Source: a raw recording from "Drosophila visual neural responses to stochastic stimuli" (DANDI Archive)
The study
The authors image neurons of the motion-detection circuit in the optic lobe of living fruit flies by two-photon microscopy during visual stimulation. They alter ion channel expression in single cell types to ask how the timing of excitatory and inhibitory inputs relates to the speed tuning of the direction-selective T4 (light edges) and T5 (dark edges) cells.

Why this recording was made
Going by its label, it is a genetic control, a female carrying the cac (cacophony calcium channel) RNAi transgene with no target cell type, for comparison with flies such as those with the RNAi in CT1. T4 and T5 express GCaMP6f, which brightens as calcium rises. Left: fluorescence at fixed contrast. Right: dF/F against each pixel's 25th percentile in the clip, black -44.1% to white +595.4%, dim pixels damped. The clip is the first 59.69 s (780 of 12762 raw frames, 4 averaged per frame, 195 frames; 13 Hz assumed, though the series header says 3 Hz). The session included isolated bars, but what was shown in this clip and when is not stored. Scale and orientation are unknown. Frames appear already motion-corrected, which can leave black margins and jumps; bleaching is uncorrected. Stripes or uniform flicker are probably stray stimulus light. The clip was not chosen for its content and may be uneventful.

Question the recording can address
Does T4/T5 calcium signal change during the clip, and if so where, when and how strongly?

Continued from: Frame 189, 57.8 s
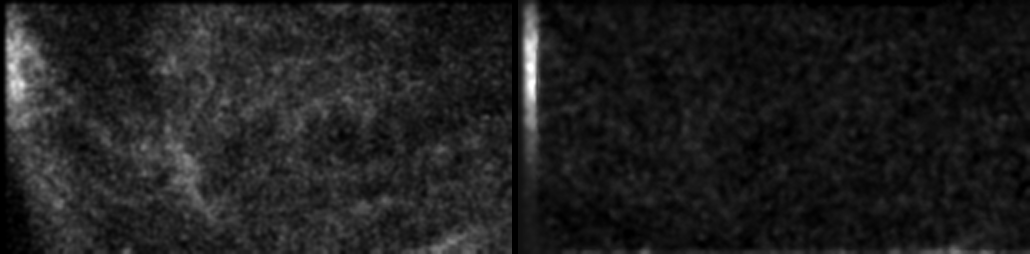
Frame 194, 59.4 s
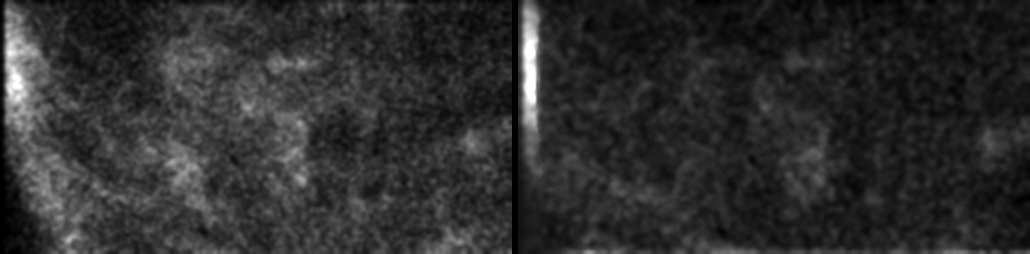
T4 and T5 leave the quiet state again, weakly and in several places. A far-margin process and a short upper central process appear by 58.5 s. The far one is clearest in dF/F at 58.8–59.1 s, at about 130–140%, and weaker by 59.4 s, as a brief calcium transient would be. A curved central process joins at 59.1 s and becomes a broader patch, raised by about 100%, by 59.4 s.

This resembles the start of activity at 9.5–10.8 s, about 49 s earlier: the same far site leads and the central neuropil follows, before any compact wave. The even lift also returns from 58.5 s, as it did from 8.6 s. A stimulus sequence beginning again would explain both. The inner strand sharpens and the rim and lower central patch brighten, but landmarks move by less than 1% of the field, so movement is at most a small part.

Over the clip, calcium signals clearly change, most convincingly in the four waves that crossed stationary tissue, two in each direction. Their timing is shared by other flies, so they are very probably visual responses, although no stimulus record accompanies them.

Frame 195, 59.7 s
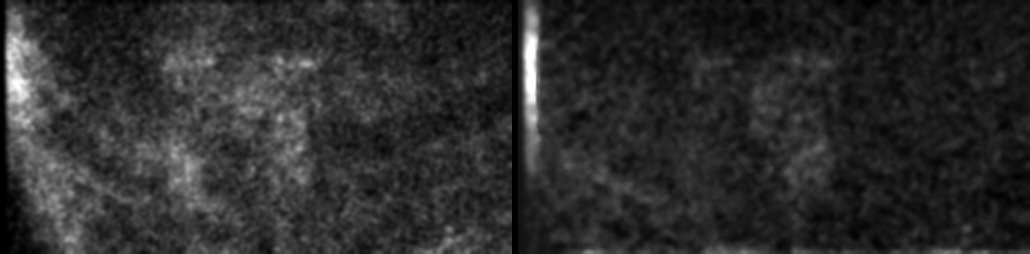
The far-margin T4/T5 process completes its brief rise, lost in both fluorescence and dF/F by 59.7 s, while the central group stays raised. About a second from appearance to loss suits a small calcium transient followed by GCaMP6f decay. The rim and the densely labelled lower central patch change little over this last step, so a depth shift is unlikely.

The signal in the central neuropil, at about 75–85% dF/F, spreads faintly upward into an arch beneath the short upper process, and a second short process appears level with it on the rim-facing side. Neighbouring retinotopic processes may be gaining calcium as the far one loses it. The far site fading as the centre rises also matches the order at about 10.8 s, before the first wave. However, the gains over this step barely exceed frame-to-frame flicker, some of the signal is the even lift of the whole field, and the clip ends before a wave could be seen. The strong dF/F strip at the image edge is probably motion there, not calcium.

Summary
T4 and T5 compare differently timed excitatory and inhibitory inputs from neighbouring points in space, so motion in their preferred direction raises calcium, which GCaMP6f reports. With no target cell type for the cac RNAi, this circuit should be normal. The processes rested until about 8.6 s, when far and then central groups brightened. Four waves followed. Two ran away from the rim along the lower margin (11.7–13.8 s and, weaker, 24.6–25.8 s); after a rest (28–33 s), two ran toward the rim along a parallel band and ended in the upper central group (33.2–35.7 s and, weaker, 45.5–47.7 s). Between the waves of each pair, processes where the first one ended stayed active: the far cluster to about 26 s and the upper central group for about ten seconds. After another rest, activity resumed at 58.5 s much as at 9.5 s. Landmarks moved by only about 1% of the field, so movement was minor.

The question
Yes. T4/T5 calcium changes in local groups, strongest along the two bands. The waves cover about a fifth to a quarter of the field width per second, raise each site by roughly 150–350% dF/F and fade within about a second. Sustained groups hold about 100–350%. Most of the 30–40% rise across the whole field at about 9–25 and 34–48 s is an even lift that also affects the darkest tissue, so it is probably stray light or out-of-focus fluorescence. Five other flies show sweeps at about 12–14 and 33–36 s, and four also at 24–26 and 46–48 s, so the waves are very probably visual responses, although no stimulus record confirms this. The movie cannot separate T4 from T5 or reveal an effect of cac RNAi. The edge strip is probably motion.

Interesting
1. The two bands prefer opposite directions. A lower-margin site reached about 300 and 160% in waves away from the rim but only 70–75% in those toward it; a site on the parallel band reached about 325 and 205% toward the rim, but under 50 and 93% away from it. These are probably neighbouring lobula plate layers, which sort T4/T5 axons by direction (PMC5582866). Moderate confidence; layers unidentified. Test: bars in known directions, with a neuropil stain.

2. The even lift rises around the first wave of each pair and falls around the second, about 12 s later. A light edge that brightens the screen, then a dark edge that darkens it, would do this, so the first wave could be mainly T4 and the second mainly T5. Low confidence. Test: stimulus logs, and imaging T4 and T5 separately.

3. Processes where the first wave ended stayed active for about ten seconds, until the second wave passed. A bar or edge resting in their receptive fields, or repeated entry of calcium, could hold them. Duration: fairly sure; cause: low confidence. Test: stop a bar at chosen positions.

